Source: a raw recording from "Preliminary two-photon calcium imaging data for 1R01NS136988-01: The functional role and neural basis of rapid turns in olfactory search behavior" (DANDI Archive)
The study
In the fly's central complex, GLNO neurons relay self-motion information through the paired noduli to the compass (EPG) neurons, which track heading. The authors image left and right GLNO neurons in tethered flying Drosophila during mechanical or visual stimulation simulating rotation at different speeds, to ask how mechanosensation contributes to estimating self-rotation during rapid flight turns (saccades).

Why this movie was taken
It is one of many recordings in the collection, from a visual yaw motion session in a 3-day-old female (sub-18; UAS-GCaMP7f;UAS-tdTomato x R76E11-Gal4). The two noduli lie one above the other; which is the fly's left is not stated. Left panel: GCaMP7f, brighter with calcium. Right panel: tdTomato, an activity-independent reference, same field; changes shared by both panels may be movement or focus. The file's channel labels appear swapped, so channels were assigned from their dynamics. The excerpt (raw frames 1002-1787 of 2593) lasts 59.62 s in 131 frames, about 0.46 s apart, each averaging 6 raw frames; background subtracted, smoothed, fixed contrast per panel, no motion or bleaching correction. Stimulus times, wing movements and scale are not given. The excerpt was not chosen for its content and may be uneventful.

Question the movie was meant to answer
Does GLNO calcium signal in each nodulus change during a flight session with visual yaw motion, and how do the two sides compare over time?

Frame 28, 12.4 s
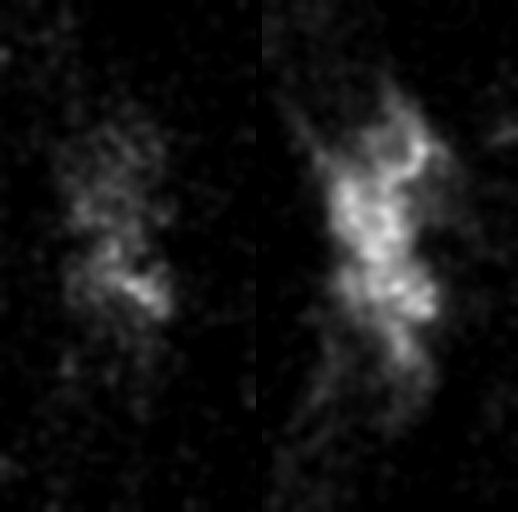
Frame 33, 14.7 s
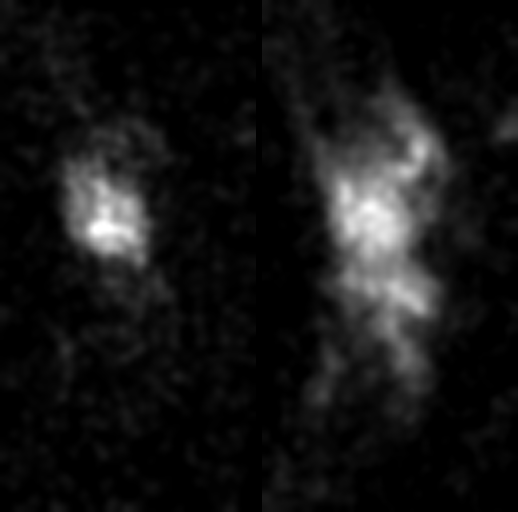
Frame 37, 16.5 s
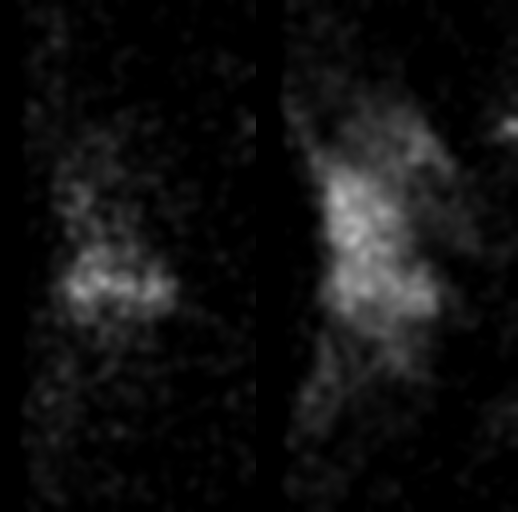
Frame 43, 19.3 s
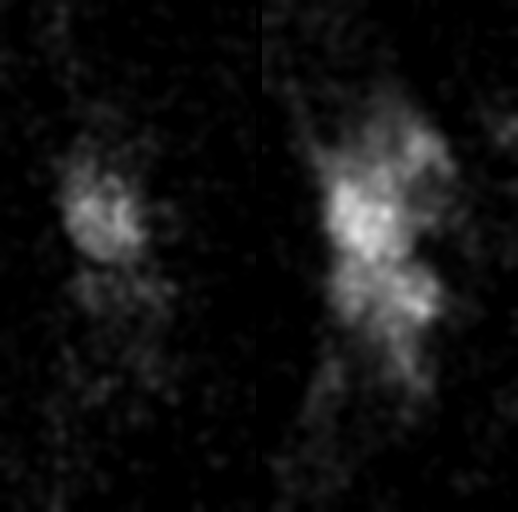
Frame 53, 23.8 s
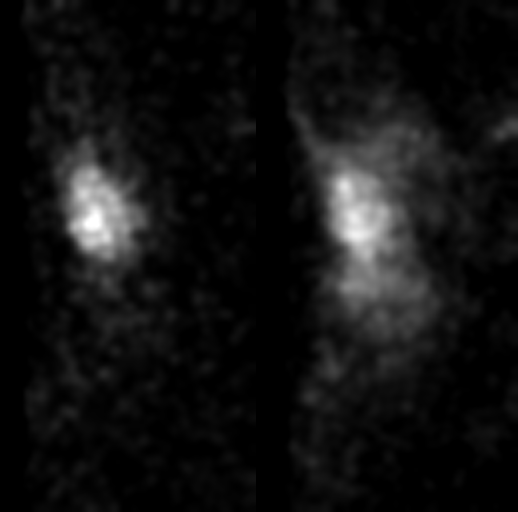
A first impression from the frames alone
The recurring quiet slot drifts from a slight lower lead to full upper dominance over four cycles. At the same cycle position the balance moves steadily: the lower side leads at 12.4-13.3 s, is equal or slightly ahead at 25.7 s, is matched at 38.1 s, and at 50.4 s the upper side only dips and still leads about threefold while the lower stays nearly dark. If the input is the same each cycle, the GLNO pair responds differently with history. Possible causes are adaptation of a weak lower drive, build-up of a persistent upper drive, a drifting steering bias, or movement and focus. The eight-second upper phase I called the longest would then be two ordinary upper phases whose separating pause failed.

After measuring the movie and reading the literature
A brief left-right swap fades, then fails once
In one flying fly, a brief handover of activity between two paired brain structures, repeating about every 12.5 seconds, grew weaker over five occurrences and failed at the last; three other flies show swings as large but no such order, so a slow change in this fly and plain irregularity both remain possible.

The tests that would settle the cause (stimulus log, wingstroke record, remaining cycles) cannot be run, and one test I could run went against calling this mere irregularity.

GLNO neurons carry self-rotation signals into the paired noduli. In this fly the two sides take turns (r = -0.75) in a 12.6 s cycle. The 3 other visual flies opened share it (12.4-12.8 s); shuffled alternations matched the fit in 0 of 300 runs in each of the 4. Of 2 mechanosensory movies, one shows no such cycle and one a weak one (p = 0.017). The cycle is probably the stimulus; that is inference.

In one brief slot the lower side takes over. It occurs five times, the first at 0-0.9 s. After tdTomato normalisation the deepest lower lead is -0.34, -0.24, -0.17, -0.16, then +0.40, with noise near 0.045. The lower side leads in 4 of 5 and fails in 1 of 5, at 50.4 s, where the upper side only dips. That fits the reader's idea of two upper phases with a failed pause. 'Steadily' is too strong: occurrences 3 and 4 are equal within noise and most of the change is the last step.

Could processing have made it? Averaging six raw frames could spread identical 0.9 s episodes across the range of the first four, but never produced the failure (0 of 2000 at each of four durations). Reference side balance drifts 23%, against a 60% fall in the lower normalised signal. The excerpt, however, limits us to five occurrences, and the slot was chosen after viewing.

Is the order more than chance? Over five it is perfect (p = 0.017, uncorrected). Large ordered changes fill 10.8% of this fly's windows against 1.1% after shuffling, and 0-1% in the other 3 visual flies. Early-only lower blips and a 14% ordered fall in the main lower peak point the same way. On the other side, a less specific permutation was not significant (p = 0.17), the main lower minimum does not weaken, and the other visual flies swing at least as far between cycles, without order.

I therefore commit only to this: in 1 of 4 visual flies a brief lower episode weakens and then fails. Irregular variation remains my leading explanation (about 0.45), not far ahead of slow steering change and response history together (about 0.40). All causes are untested. The nearest paper opened reports opponent P-EN activity in the noduli of walking flies; no paper accompanies these data.

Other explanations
(1) Slow change in the fly's steering or state, about 0.22. For: the order; wingstroke L-R was recorded in the session but is not in the file. Against: mean index per cycle 0.19, 0.17, 0.22, 0.27, only a small shift. Untested.
(2) History-dependent change of the GLNO response, about 0.18. For: the order, early-only blips, and the 14% ordered fall of the main lower peak. Against: the main lower minimum index does not weaken; 0 of 3 other visual flies show it. Untested.
(3) Stimulus differed between cycles or at 50.4 s, about 0.12. For: the study uses several simulated speeds. Against: four flies share a period, which does not show that each cycle had equal speed. Untested.
(4) Movement, focus, bleaching or averaging as the whole cause, about 0.03. tdTomato up/low at the slots drifts from 1.09 to 1.34 (23%), in the direction of the effect. The G/R ratio corrects for it, and lower G/R falls by 60% from first to last. Averaging six raw frames could produce the spread of the first four: identical simulated 0.9 s episodes give -0.39 to -0.14 (1st-99th percentile). It cannot produce the failure: 0 of 2000 reach +0.40 at any of four durations, given the assumed 0.5 s decay.

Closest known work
Nearest: PMC5440168 (opened, passages): P-EN calcium in the paired noduli flip-flops with turn direction in walking flies. Same: opponent left-right activity in the noduli. Differs: P-EN not GLNO, walking in darkness, and the passages read do not compare repeated cycles. What would be left as new is only the weakening of one brief episode in GLNO in flight, in one fly, cause untested.
PMC10175609 (opened, passages): locust nodulus columnar (CL2) neurons are tuned to simulated yaw direction, with TN/GLNO neurons proposed as an input; no slot-by-slot history seen. PMC9477501 (opened, passages): GLNO neurons, four in number, input to PEN; anatomy. PMC10522332 (opened, passages): adaptation suppresses or reverses optomotor turning over seconds; a possible history mechanism, but behaviour within a long stimulus. PMC9523382 (opened, passages): in head-fixed flight, saccade execution varies from trial to trial and saccades alter some HS cells; supports self-generated turns as a source of variability, in other cells. PMC3810598 and PMC4443275 (state and adaptation effects in fly motion neurons) were seen only as search hits, not opened.

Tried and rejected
Movement: registration shifts at most about 5 displayed pixels (about 1.3 raw) and do not change the result. ROI choice: three sets agree. Bleaching/focus: tdTomato side balance drifts 23%, too small alone. Saturation: 0.04% of green pixels. Six-frame averaging: could account for the spread of the first four, rejected for the failure. Whole-trace upper drift: per-cycle means change little. Chance period: shuffled dwell segments reached the observed fit in 0 of 300 runs in each of 4 visual flies; mechanosensory p = 0.36 and 0.017. 'No trend in any fly': my first permutation test suggested this, but the window test matched to the finding contradicts it for this fly, so that claim is withdrawn. Hand-picked 'slot B' events gave a similar decline, but at fixed phase gave none, so they are not used as a second drifting slot.

